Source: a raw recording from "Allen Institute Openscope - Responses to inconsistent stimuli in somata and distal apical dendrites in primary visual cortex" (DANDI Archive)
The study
Mice head-fixed on a running disc were habituated to consistent visual sequences. Inconsistent events were then introduced over several sessions during two-photon imaging of cell bodies or distal apical dendrites of layer 2/3 or layer 5 pyramidal neurons in primary visual cortex.

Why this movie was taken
It is one of 50 sessions from 13 mice, not selected for what it shows and possibly uneventful. Awake male, Cux2-CreERT2;Camk2a-tTA;Ai93, 92 days old; plane of layer 2/3 distal apical dendrites, 75 µm deep (a few cell bodies possible). GCaMP6f brightens when calcium rises. Left: fluorescence at fixed contrast. Right: dF/F against each pixel's median in this clip, black 0% to white +214%, dim pixels damped; steady brightness therefore appears dark. 160 frames, 0 to 47.57 s, about 0.3 s each (9 raw frames averaged, so brief events are blurred); single plane, motion-corrected by the authors, smoothed; 1.04 µm pixels; may be rotated or mirrored. Squares flow leftward (temporal to nasal) at 50 degrees/s throughout; 25% reverse at 13.7-16.7 s and from 46.7 s to the end. Running is near 0 until about 22 s, then about 3-7 cm/s until about 46 s; pupil about 0.36-0.46 mm before 22 s, 0.53-0.67 mm after.

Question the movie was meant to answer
Does dendritic calcium activity change with inconsistent flow or with running and pupil size, and if so where and when?

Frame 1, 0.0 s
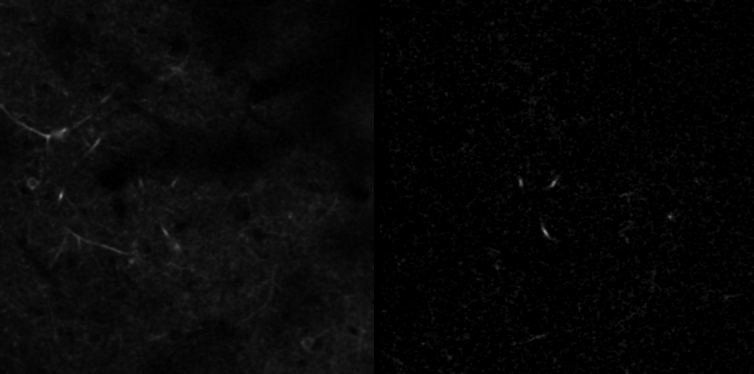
The tissue is superficial primary visual cortex, where layer 2/3 pyramidal neurons send apical dendrites up toward layer 1. There, branches receive long-range feedback and neuromodulatory input, while feedforward visual drive arrives largely nearer the soma. Calcium enters these branches through NMDA receptors and voltage-gated channels during local dendritic spikes, or when somatic action potentials propagate back, and GCaMP6f brightens in response. The experiment asks whether reversing a quarter of the flowing squares, a violation of learned flow, alters this dendritic activity, and whether running and arousal do so.

At present the flow is consistent, the mouse is nearly still and its pupil is small. Most of the tuft is quiet: the long branched dendrites are bright in fluorescence but almost absent from dF/F, so they sit near their usual calcium level. Three short dendritic segments are clearly above their medians, two side by side and one below them. Their simultaneous elevation and closeness suggest sibling branches of one neuron, probably caught in a shared calcium event, though one frame cannot show this. A few ring-shaped profiles are probably cell bodies with indicator-free nuclei, and the broad dark bands are probably shadows of overlying blood vessels.

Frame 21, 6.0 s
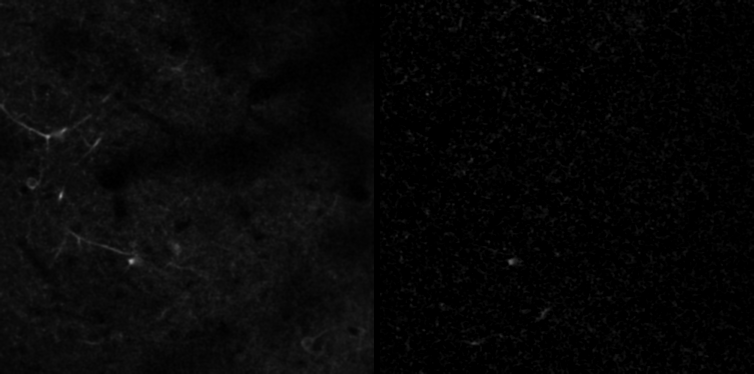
Several neurons' tufts take turns firing calcium events while the flow stays consistent and the mouse stays nearly still, so this is baseline activity with no violation or running to drive it. The three segments active at the start are back to baseline within one 0.3 s average, as expected for GCaMP6f after a brief event. From 1.5 to 2.1 s a group of upper dendrites fires strongly, peaking at 1.8 s: a V-shaped branch point, several segments around it and an outer segment in line with one arm of the forked dendrite rise and fall together. The forked junction stays steady, so the outer segment probably belongs to this upper neuron.

At 5.4 s a second tuft fires. A compact hub at the end of the long lower dendrite brightens together with short branches and a thin branch reaching about 110 µm away, so the hub is probably where an apical trunk divides; recruitment this wide fits back-propagating spikes or a regenerative tuft spike. A separate set of branches near the top edge rises in the same average. The thin branches lose most of their calcium by 5.7 s and only the hub stays elevated at 6.0 s. The long lower dendrite does not rise with the hub, so it is probably another cell's.

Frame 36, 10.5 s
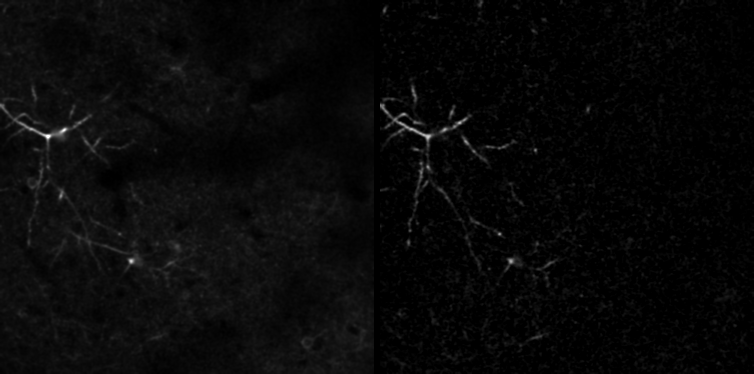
One neuron's apical tuft has fired a calcium event that fills nearly all its visible branches. Between 10.2 and 10.5 s, within one average, the forked dendrite's junction, its arms and thin daughter branches well over 100 µm away rise together from baseline. Such uniform recruitment fits back-propagating somatic spikes, probably a burst, or a regenerative tuft spike, better than input to one branch; apical calcium alone cannot separate them. Flow is still consistent and the mouse nearly still, so neither a violation nor running is needed.

Before this, activity was sparse: the upper group fired again at 7.2–7.5 s and weakly at 8.7 s, with near silence around it and only a few spots at 9.6 s.

The outer segment lights with the upper group at 7.2–7.5 s but not with the forked tuft now, which supports its assignment to another neuron. The second tuft's hub and short branches begin to rise at 10.5 s in the same average as the forked neuron. Because the second tuft fired without it at 5.4 s, the two are separate neurons that are coactive this time.

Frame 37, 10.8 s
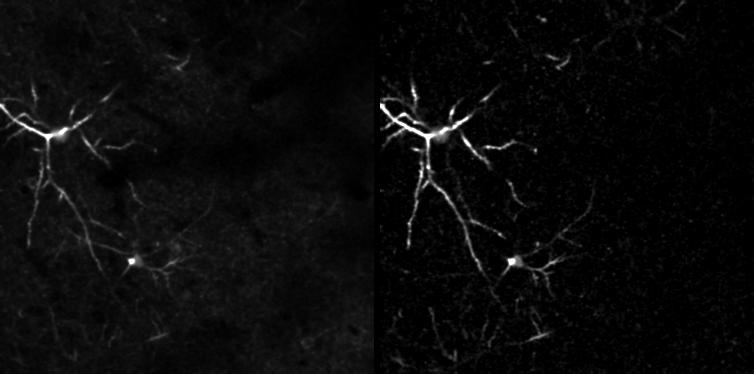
The large event is still building and now involves at least two tufts. The forked neuron's calcium rises steeply from junction to thin daughter branches, and further faint branches emerge. The larger signal may reflect continued firing, probably a burst, but a brief event that began late in the previous 0.3 s average would also look larger in this one.

The second tuft's hub brightens too, along with its short branches and its long thin one. It recruits much the same branches as at 5.4 s, which supports its reading as the branch point of a second tuft. A soft glow beside each hub is probably its trunk, rising obliquely from below focus.

The upper group, the branches near the top edge and dendrites in the lower field join in, so several neurons are probably coactive. Shared visual drive or a spontaneous network fluctuation could explain this; the violation is still about 3 s away and the mouse is nearly still. The opposite side stays quiet, though damping of dim pixels could hide weak responses.

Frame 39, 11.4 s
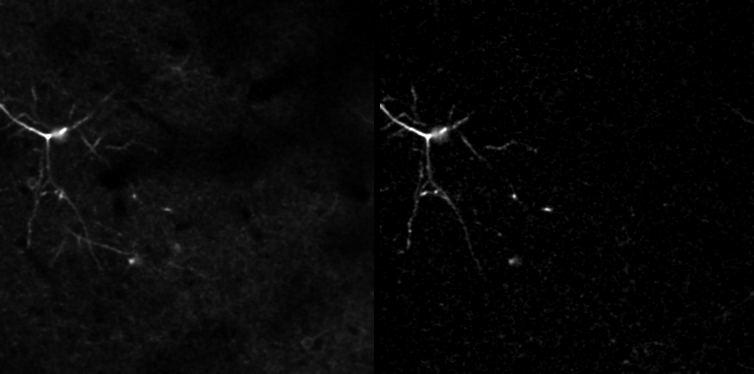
The large event is ending: firing has probably stopped, and pumps and exchangers are clearing calcium from both tufts. The dendrites near the top and bottom of the field fade first, mostly by 11.1 s. The second tuft's radiating branches weaken then too, and by 11.4 s only its hub and adjacent glow remain.

The forked neuron outlasts them, perhaps because it fired more or longer. Its thin daughters dim in place while the junction and one thick arm stay bright. Thin dendrites have more membrane per volume, so they usually clear calcium faster; display saturation also hides early decline at the junction.

Two compact spots appear between the tufts at 11.4 s, with a short active segment bridging two fading daughters. Because these rise as their surroundings fall, they probably belong to other neurons' processes crossing the plane, although local dendritic events are possible. This whole rise and decay precedes the flow violation.

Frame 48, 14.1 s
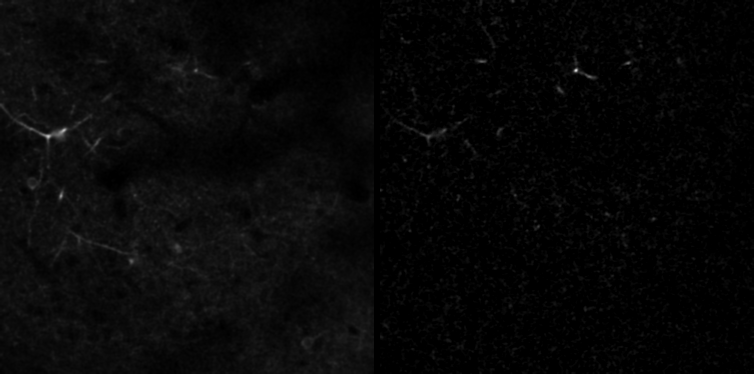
The first calcium events within the violation are sparse and local. The forked neuron finishes clearing its burst first: its thin daughters are close to baseline by 12.3 s, its junction and thick arm fade through 12.6 s, and mainly the soft glow persists at 13.2 s. That order supports the glow being a thick trunk below focus, where a low surface-to-volume ratio slows extrusion. At 13.5 s, just before the reversal, the branches near the top edge and some in the far lower corner are briefly active, so the field is not silent when the violation begins.

At 13.8 s, just after a quarter of the squares reverse, a small three-way branch point and scattered segments in the upper field become active, and they persist at 14.1 s. This branch point lies beside the V-shaped one of the upper group but is a different structure; the upper group itself is quiet, so another neuron is probably firing. The forked neuron then rises weakly at its junction, both arms and a nearby daughter. The second tuft stays quiet.

The three-way branch point had no comparable event earlier, so its timing allows a response to the violation, by direct visual drive or feedback. One onset cannot separate response from coincidence, and the forked neuron fired far more strongly under consistent flow. The mouse remains nearly still, making running an unlikely cause.

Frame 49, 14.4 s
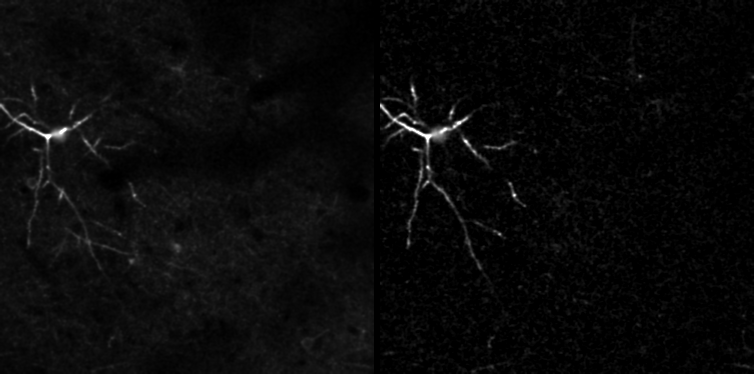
The forked neuron has fired a second tuft-wide calcium event, about 0.7 s into the violation. Its junction, both thick arms and thin daughters more than 100 µm away rise steeply together within one 0.3 s average. The weak signal at 14.1 s now looks like the start of this event. Largely the same branches are recruited as at 10.8 s, again favouring back-propagating spikes, probably a burst, or a regenerative tuft spike over input to one branch.

This time the neuron is nearly alone. The second tuft's hub stays quiet, the three-way branch point in the upper field has returned to baseline, and only faint segments appear elsewhere. The long lower dendrite shows no rise along its length beyond the stretch where an active daughter crosses it, so it probably belongs to another cell.

A cell-specific response to the reversed squares is possible, but this neuron fired similarly under consistent flow, so its spontaneous or ordinary visual firing remains equally plausible.

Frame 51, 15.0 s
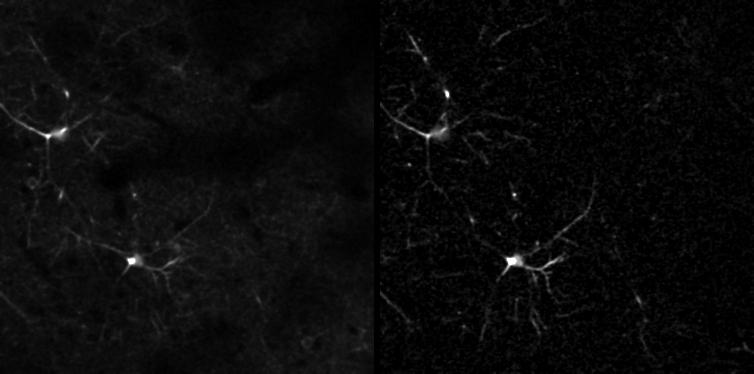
The second tuft has now fired a calcium event about 1 s into the violation, while the forked neuron recovers. At 14.7 s the second tuft's hub, short branches and long thin branch rise together, and by 15.0 s the hub is brighter still, possibly from continued spiking. The forked neuron is already dimming at 14.7 s, and its thin daughters fade ahead of the junction. The two tufts overlapped at 10.8 s but now peak in succession, so their activity is only loosely related, perhaps through shared input.

The long lower dendrite rises faintly beside the hub but not along its far stretch. Stray light from the bright hub can explain that, so it still reads as a separate cell.

At 15.0 s a compact spot and a thin process above the forked neuron brighten strongly, with fine branches around them. The same set lit at 0.3 and 3.0 s under consistent flow, so it is probably a further neuron's tuft joining in.

Three neurons firing during the violation is suggestive, yet all had fired before it; the mouse remains nearly still.

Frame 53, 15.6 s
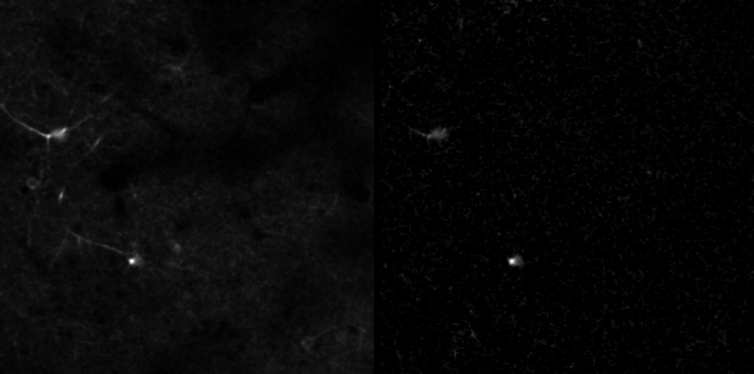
Firing has probably stopped across both tufts, and calcium is being cleared while a quarter of the squares are still reversed. The second tuft's radiating branches and the long thin one drop most of their signal by 15.3 s, leaving only the hub and its glow at 15.6 s. The forked neuron keeps a faint arm and the glow, which now nearly matches its junction, as in the earlier recovery. That repeated order supports fast extrusion in thin dendrites and slow extrusion in thick trunks.

The compact spot and thin process above the forked neuron, and the scattered faint branches, also fall together by 15.3 s and are essentially gone at 15.6 s, as expected for a brief event in another neuron.

The violation therefore does not sustain dendritic activity here. Any response is transient, and it still resembles the earlier spontaneous or visually driven events.

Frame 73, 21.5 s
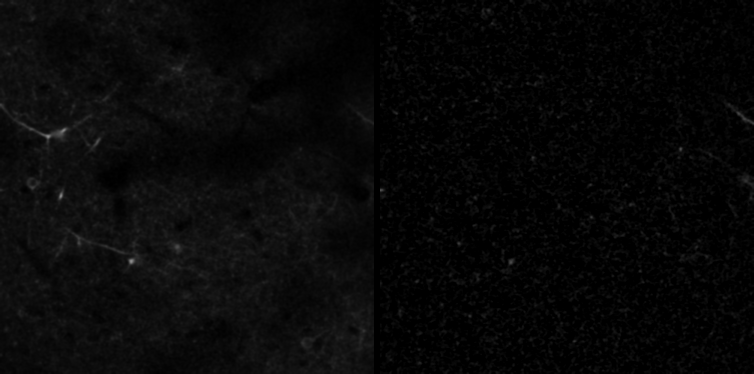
Dendritic activity falls back to a sparse baseline once normal flow returns, until the second tuft fires again before any sustained running. At 16.5 s, just before the reversed squares revert, the forked neuron's junction and arms rise again, far less than at 14.4 s and with only a trace in its long descending daughters, probably from fewer spikes. The compact spot above it and its associated branches fire strongly at 16.5 and again at 17.1 s, while the second tuft's hub is clearing.

By 17.7 s little but the presumed trunk's glow remains clear. At 18.5 s several compact spots near one arm brighten together while the junction stays quiet, so they are probably another neuron's branches crossing the plane. Activity then dwindles to near silence at 20.6 s.

At 20.9 s a long arched dendrite, a short process above it and a soft glow at the opposite edge rise together. At 21.2 s the second tuft's hub, short branches and long thin branch all light without the forked neuron, and by 21.5 s only a remnant at the hub is left. Flow is consistent and the mouse still, so this tuft-wide event needs neither violation nor running.

One of the forked neuron's two large events so far, and one weaker event, fall within the violation, which is suggestive, but one violation cannot exclude chance.

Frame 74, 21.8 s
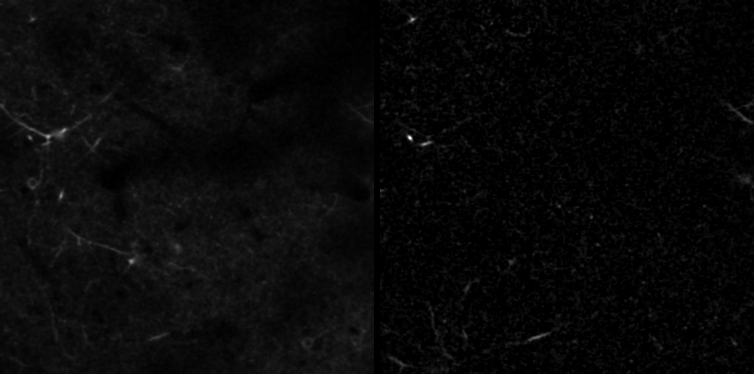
Several small sets of dendrites fire together just as running is about to begin. A compact spot and a short segment light right beside the forked neuron's junction, while its own arms rise only slightly above baseline and its long descending daughter does not, so they probably belong to another neuron's branch passing there. A small branch point near the upper edge and several thin processes in the lower field also appear within one 0.3 s average.

Brain movement is a fair alternative at this moment, since the plane often shifts in depth when mice start to move and in-plane motion correction cannot undo that. However, the lower-field processes lit as a similar set at 10.8 and 18.8 s while the mouse was still, and the steady dendrites keep their brightness. The second hub is only finishing its decay from 21.2 s. Calcium entry into one or a few recurring neurons is therefore the better explanation. Neuromodulators released with arousal, such as noradrenaline and acetylcholine, could raise dendritic excitability, but these sets do not require it.

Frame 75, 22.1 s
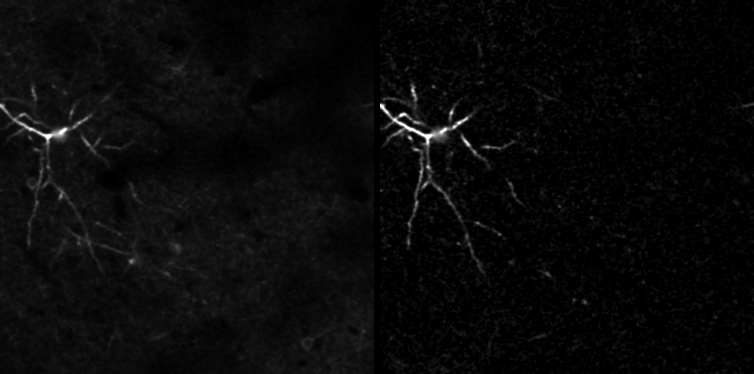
The forked neuron has fired another tuft-wide calcium event, this time as the mouse starts to run. Its junction, both thick arms, the glow of the presumed trunk and thin daughters more than 100 µm away go from near baseline to strongly elevated within one 0.3 s average. Its familiar branches light together while the second hub stays low. A focal shift would not do this, so calcium entry is the better explanation, probably from a back-propagating burst or a regenerative tuft spike.

The processes that appeared at 21.8 s are on their way out: the upper branch point vanishes, the lower-field processes fade, and the spot beside the junction is dimmer though still clear. A fall over a few hundred milliseconds is what short calcium events in thin dendrites look like, although a momentary depth shift is not excluded.

Arousal may have lowered this neuron's threshold, since neuromodulators accompany running in other studies; disinhibition has also been proposed, but it depends on visual context (PMC5030095). However, the neuron fired comparably while the mouse was still, so one coincidence cannot establish a cause.

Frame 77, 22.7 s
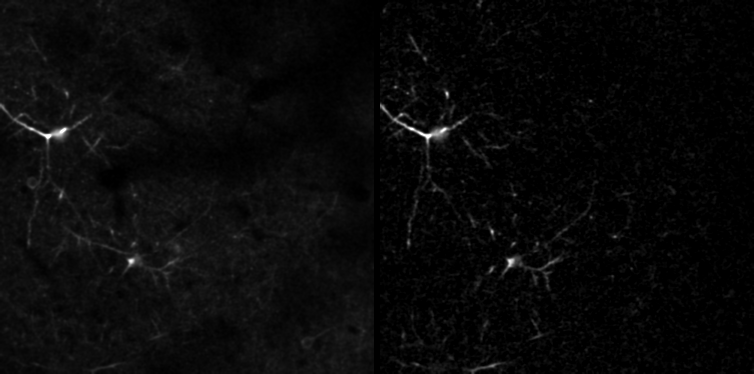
The second tuft has now fired, about 0.6 s after the forked neuron, as running begins under consistent flow. The forked neuron stays strongly elevated at 22.4 s, then its thin daughters dim by 22.7 s while its junction, one thick arm and trunk glow remain bright. Within that same 0.3 s, the second tuft's hub, short branches and long thin branch brighten together, again fitting back-propagating spikes or a regenerative tuft spike.

The compact spot above the forked neuron and its fine branches light in the same average, as they did with the second tuft at 15.0 s. A dendrite at the bottom edge and scattered thin processes also appear, so several neurons are coactive around running onset, although a small depth shift could reveal a few of the faintest.

The same forked-then-second order occurred during the violation, so that sequence is not specific to reversed squares. The second tuft also fired without the forked neuron at 21.2 s, so it does not need to follow it.

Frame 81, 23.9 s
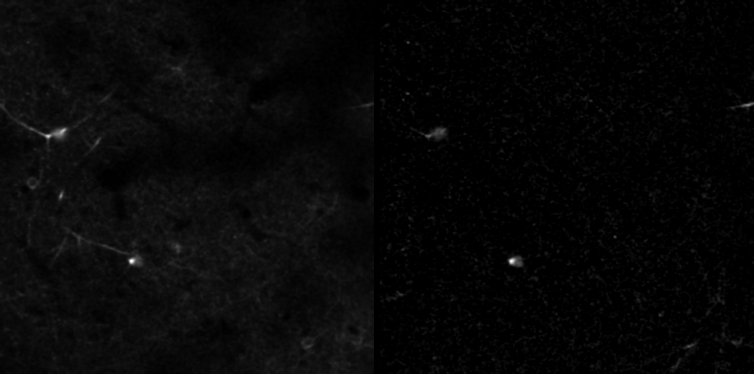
The second tuft reaches its strongest calcium level about a second into running and then clears, so running, like the violation, does not hold these dendrites active. At 23.0 s its hub, the long thin branch, the short branches and finer processes beyond them are all strongly elevated, fitting a burst of back-propagating spikes or a regenerative tuft spike. Most thin branches fade by 23.3 s, and by 23.9 s only the hub and adjacent trunk glow remain. The forked neuron follows the same order and keeps only its glow and a trace of one arm, as expected if thin dendrites extrude calcium faster than thick trunks.

The long lower dendrite barely rises even at this peak, which again favours a separate cell.

As both tufts quieten, a dendrite at the opposite edge brightens from 23.6 s, and faint branches appear in the far lower corner by 23.9 s. Activity has probably passed to other neurons, although a depth shift during running could reveal some of these processes.

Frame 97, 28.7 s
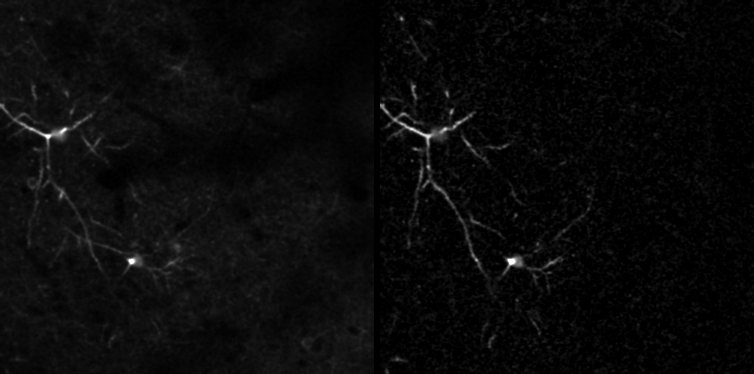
Both tufts are active again about six seconds into running, after a lull that shows running does not keep these dendrites continuously active. They clear by 24.8 s, apart from a trace of the forked neuron's trunk glow, and the field is nearly silent at 26.3 s with the mouse still running.

A branch point at the near lower edge and segments near it light together at 24.5–24.8 s, are quiet by 25.4 s, and return together at 27.2 s. Such repeated pairing suggests one neuron, or a few that share input. At 25.7 s a rounded profile just above the second hub lights faintly with its own long branch while the hub is silent, so a neighbouring neuron has its trunk or cell body there.

The second tuft then fires twice. At 27.5 s its hub, short branches and long thin branch are strongly elevated while the forked neuron shows only a faint rise; by 28.4 s the branches are close to baseline and the hub has dropped to about a third. At 28.7 s the branches light again in the same 0.3 s average as the forked neuron's event reaches its thin daughters. The earlier forked-then-second order is therefore not a fixed sequence. Flow is consistent, so no violation is needed.

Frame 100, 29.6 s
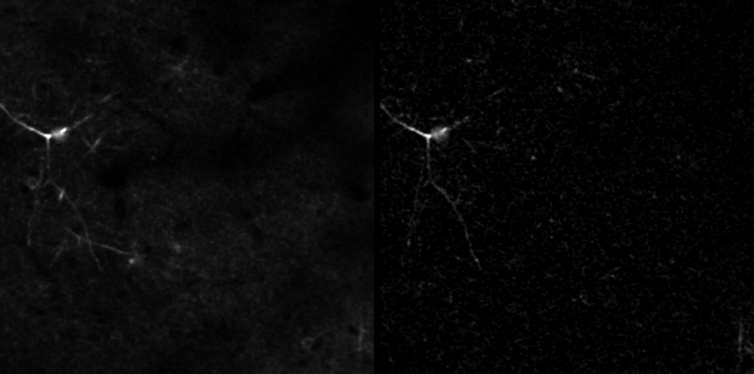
The two neurons part company: the forked neuron reaches its peak just as the second neuron stops firing. At 29.0 s the forked neuron's junction, arms and thin daughters are brighter still, probably from continued spiking, while the second tuft's radiating branches have vanished and its hub has dropped sharply. Opposite changes within one 0.3 s average argue against a shared arousal signal directly setting both cells' calcium, although arousal could still bias when each fires.

The divergence also helps assign branches. The side branch pointing toward the second hub and the isolated segments beside the forked arms strengthen as the second tuft falls, so they probably belong to the forked neuron.

From 29.3 to 29.6 s the forked neuron clears too: most fine branches fade, its long daughter lingers faintly, and the junction and trunk glow last longest. A process in the far lower corner appears by 29.6 s, either newly active or moved into focus. The mouse is still running, and flow remains consistent.

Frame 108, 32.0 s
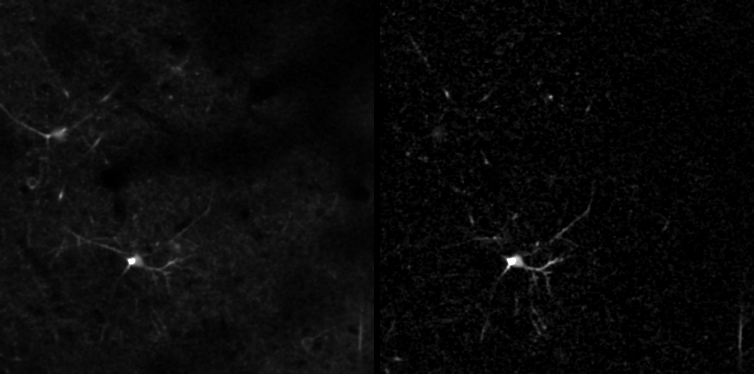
The second neuron takes over with repeated tuft-wide events while the forked neuron falls nearly silent, so running still does not bring the two into step. The second hub rises weakly at 29.9 s and decays by 30.5 s. At 30.8 s its short branches and long thin branch light together, then dim at 31.1 s, though the hub stays bright. The branches are elevated again at 31.7 and 32.0 s, probably reflecting successive spike bursts that add calcium before the thick hub can clear. The forked neuron shows only a faint rise at 30.8 s, then fades to its trunk glow.

Other cells join briefly. Branches converging at the opposite edge appear at 29.9 s and leave a compact glow until 30.8 s, probably a third tuft clearing in the usual order. At 31.1 s the outer segment lights with the upper group, again supporting a separate neuron. The far-corner process appears and vanishes between averages, so depth shifts remain possible. Flow is consistent throughout.

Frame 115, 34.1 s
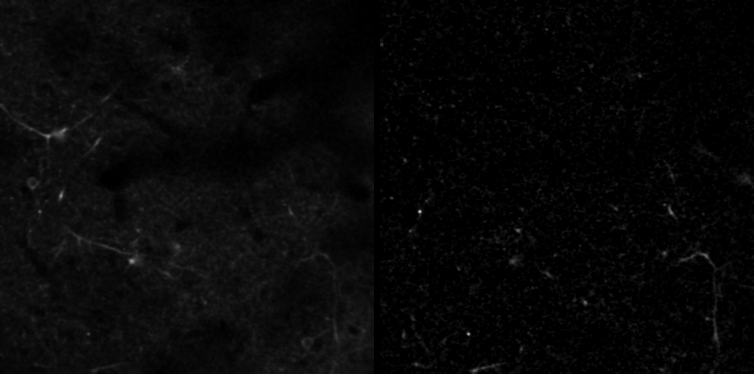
The second neuron winds down while activity passes briefly to other cells, so running accompanies a changing set of active tufts. Its radiating branches lose most of their calcium by 32.3 s, rise weakly at 32.9 s, probably with a smaller burst, then clear. Its hub nears baseline by 34.1 s, and the forked neuron shows only a faint rise at 32.9 s.

A glow and branch just above the second hub light at 32.3 and 33.8 s, when the second tuft's own branches are quiet. Some short processes I grouped with the second tuft therefore probably belong to a neighbouring neuron with its own trunk.

Upper dendrites fire at 32.3 s, a tuft converging in the far lower corner at 32.6 s, and a long arched dendrite near the opposite edge at 34.1 s. The steady forked junction favours calcium events over a large focal shift, but two pinpoint spots persisting about a second may have drifted into focus. Flow remains consistent.

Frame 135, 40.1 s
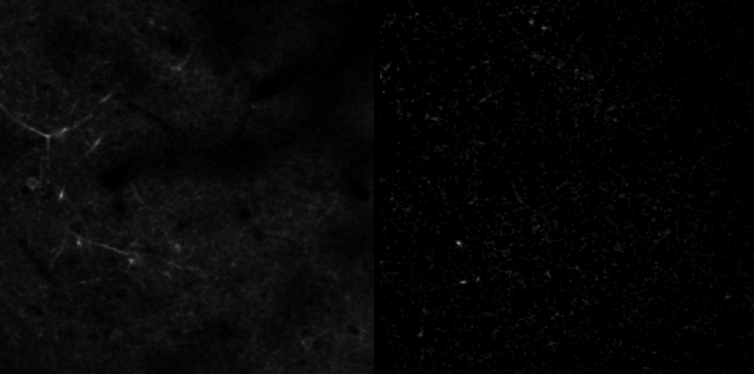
Activity passes between at least four sets of dendrites during these six seconds of running, and the two main tufts take only modest parts. The upper group fires strongly from 34.4 to 35.3 s, with its outer segment, the segments around it and its V-shaped branch point rising together; all are near baseline by 35.9 s, and the same set lights again at 38.9–39.2 s. The forked junction does not join either time. Such repeated pairing strengthens the case that these branches belong to one other neuron, driven by spikes or tuft spikes.

At 34.4 s many thin branches radiating from a point between the main tufts light for a single average, probably a whole tuft of a further neuron. At 36.5 s the forked neuron fires a smaller event: its junction, arms, side branch and one descending daughter rise, while the other long daughter stays near baseline. Fewer spikes, attenuating on their way into the tuft, could explain that. The second tuft rises weakly at 37.7 s and more fully, with its long thin branch, at 39.5 s.

The arched dendrite, a short process above it and a soft glow at the opposite edge return together at 34.7 and 37.1 s, as they did at 20.9 s before running, so they are probably one neuron firing repeatedly. Flow remains consistent.

